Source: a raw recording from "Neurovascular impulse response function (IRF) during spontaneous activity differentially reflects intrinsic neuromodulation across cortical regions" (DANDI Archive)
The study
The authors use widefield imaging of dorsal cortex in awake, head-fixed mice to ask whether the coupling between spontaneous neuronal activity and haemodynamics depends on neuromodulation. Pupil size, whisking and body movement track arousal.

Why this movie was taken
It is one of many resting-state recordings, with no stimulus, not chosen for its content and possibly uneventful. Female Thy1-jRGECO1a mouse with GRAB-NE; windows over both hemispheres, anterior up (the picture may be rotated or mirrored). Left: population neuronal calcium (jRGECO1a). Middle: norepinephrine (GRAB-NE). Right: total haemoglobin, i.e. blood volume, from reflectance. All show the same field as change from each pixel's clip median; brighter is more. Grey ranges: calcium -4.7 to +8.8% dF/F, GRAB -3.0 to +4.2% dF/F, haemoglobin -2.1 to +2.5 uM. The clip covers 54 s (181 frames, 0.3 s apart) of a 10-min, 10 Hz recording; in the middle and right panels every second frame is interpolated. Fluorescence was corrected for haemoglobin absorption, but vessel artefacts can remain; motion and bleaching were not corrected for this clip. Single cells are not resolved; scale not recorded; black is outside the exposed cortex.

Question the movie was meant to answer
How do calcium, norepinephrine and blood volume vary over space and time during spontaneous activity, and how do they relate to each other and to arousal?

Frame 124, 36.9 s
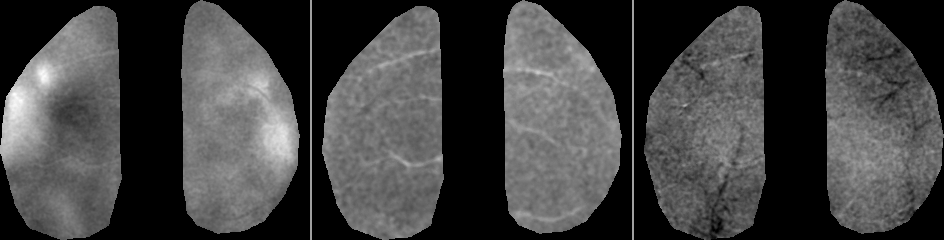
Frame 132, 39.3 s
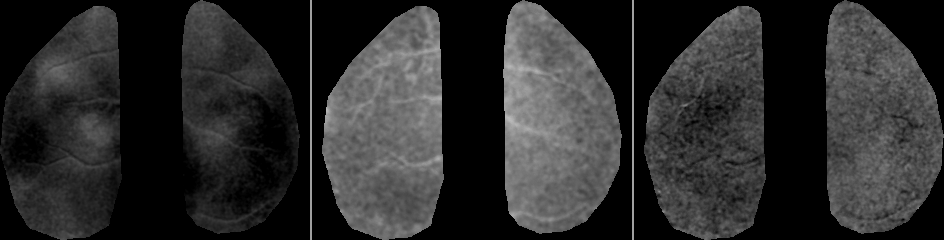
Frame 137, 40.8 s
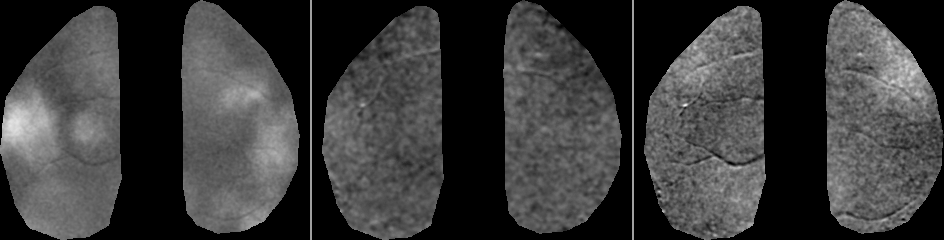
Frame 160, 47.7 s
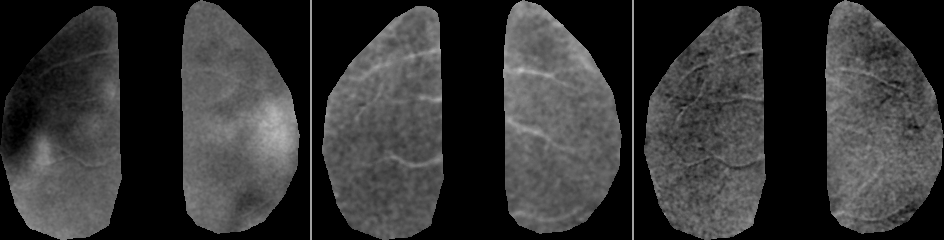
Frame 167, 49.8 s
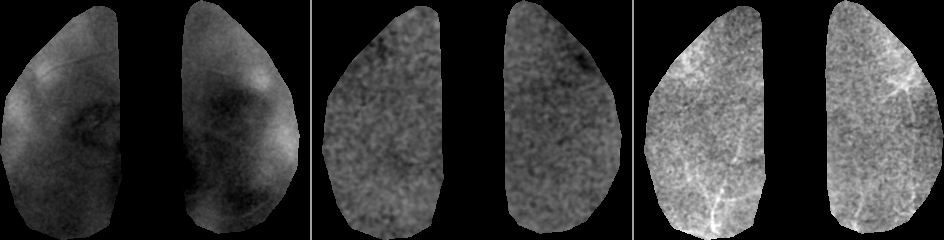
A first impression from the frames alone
Firing strength does not predict the blood-volume response: small sustained foci recruit vessels, a strong lateral flash barely does. Seen: anterolateral firing is followed by near-mirror blood-volume rises at 39.9-40.8 s and 49.2-49.8 s, the latter with a star of branching vessels. The 44.7 s lateral burst, among the brightest in the clip, is followed by little local rise (46.2 s; Note 18). Inference: activity integrated over several hundred milliseconds, the proximity of a feeding arteriole, or the vascular tone already present may set the response more than peak calcium. It bears directly on whether coupling is fixed or state dependent.

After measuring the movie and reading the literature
Uneven blood-volume responses mostly fit one linear rule
In a resting mouse cortex, small frontal-side bursts were sometimes followed by more blood than a brighter side burst, and for most bursts (26 of 33) the direction of the local change was predicted by one fixed response curve summing the last two seconds of activity, although the size of the frontal responses was underestimated.

First, what could not be settled: the cause of the global blood-volume swings, the role of vascular tone, and whether anterolateral cortex has higher gain. These need the full ten-minute recordings and manipulations. The 48.6 s response is larger than any model I fitted predicts.

The events exist. A lateral burst of 6.6 %dF/F at 44.7 s was followed by -0.2 uM; anterolateral foci of 3-5 at 48.0-48.6 s by +1.5 to +1.9 uM. Peak strength is indeed a poor guide: over 33 regional events its correlation with the local response is -0.30. But the regional rule fails: blood volume rose clearly after 5 of 16 anterolateral and 5 of 17 lateral events, and the regional difference gives p = 0.11, with events that are not independent. The brightest anterolateral event preceded a fall.

Two components describe the data. A global swing holds 67% of block variance and supplied 1.54 uM of the 48.6 s rise. Calcium alone does not predict raw blood volume in this clip (r 0.05); adding norepinephrine gives 0.53, but accounts for under half of the 48.6 s anterolateral rise and fails in the same mouse's other movie (0.03).

With global means removed, one kernel for all cortex predicts held-out local blood volume at r 0.62; none of 34 shifts and no wrong-place calcium comes near. It succeeds in 4 of 5 movies and fails in rec_16137865. Held out, it gets the sign of 26 of 33 events. It predicts no lateral rise at 44.7 s and rises at the foci, but about half their size, and it is wrong at 10.2 s. The reader's refutation test is thus met for direction, not for amplitude.

The integration idea is therefore right, but a fixed linear kernel already integrates; no change in coupling need be invoked. A higher anterolateral gain (1.22 vs 0.93) has an interval that touches zero. Prior tone is not separable from regression to the mean.

Processing could contribute. Subtracting the global mean defines the local component and can induce opposite-signed changes elsewhere; though both nulls had it too. Calcium sampled each 0.3 s misses parts of bursts; HbT is real only every 0.6 s; the 54 s clip and median subtraction invite selected comparisons; motion was uncorrected. Cross-talk is unlikely to drive the fit, since correlation peaks at 0.9-1.2 s.

The nearest opened paper, PMC10592480, already describes near-linear resting coupling; PMC4922613 a pupil-linked global component; PMC11792086 regional differences. I judge this largely known. The source article was not readable.

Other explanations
1. Higher gain in AL cortex: AL 1.22 vs lateral 0.93, difference CI -0.04 to 0.64; same mouse, other movie 0.88 vs 0.73, CI -0.33 to 0.59; a separate AL kernel does not improve held-out R2 (0.25 vs 0.29). Same direction twice, neither resolved; ~15%. 2. Prior vascular tone: response vs prior HbT r -0.67, but -0.74 at arbitrary times, so indistinguishable from regression to the mean; ~10%, cannot be settled in 54 s. 3. NE event by event: r -0.01 between event response and NE at the event; a global signal cannot alone make a regional difference. Contribution to the global part plausible, incomplete (48.6 s). 4. Special feeding arteriole: vessel 2.00 vs surround 1.96 uM; this tests one vessel only and no arteriole proximity map was made. 5. Saturating relation: tanh input has lower r and R2 than linear in all 5 movies, but in rec_16137865 the gap is trivial (0.176 vs 0.183), so disfavoured in 4 of 5; there a rectified input does better (0.365). 6. Artefact: vessel embossing from motion near 45.0 and 46.2 s, not registered. Calcium-haemoglobin cross-talk would act at lag 0; correlation peaks at 0.9-1.2 s in 5 of 5 movies, with lag-0 values -0.01 to 0.26.

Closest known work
Nearest opened paper: PMC10592480 (passages read): widefield calcium and HbT in awake mice; neural events followed by HbT rises in almost all regions, consistent with convolution by a gamma-shaped response that smooths away fast activity; it says consistency across regions was not fully evaluated. Differs: no NE sensor and, in the passages read, no burst-by-burst regional contrast. PMC4922613 (passages read): local part plus larger global part linked to pupil; visual stimuli, no calcium or NE. PMC11792086 (passages read): resting coupling differs among regions (retrosplenial, motor, sensory); no single-burst test in passages read. Dandiset record (opened): calcium+NE model, regional IRF. PMC7758068 (abstract only): arousal-dependent coupling in sleep. PMC5816345 not openable. Left as new: only a possible AL gain difference, unresolved here.

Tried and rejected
Peak, duration and five-frame integral as predictors of raw response in main: -0.03, -0.06, 0.01; integral reaches 0.26 for the local response. So a crude integral is not a good predictor of raw HbT. Calcium-only kernel on raw HbT: r 0.05, within shift null, in main; works only in rec_16137847 (0.52). Region- or block-specific kernels: no better held-out for the local part. Calcium+NE: main 0.53, others 0.03, 0.64, 0.43, 0.59. Non-aligned windows gave poorer calcium+NE fits for events (e.g. AL 48.6 s +0.31/+0.22 vs +1.96/+1.97; lateral 44.7 s -0.82/-1.07 vs -0.14/+0.12). Pupil not fitted: only 2 s means over 54 s.

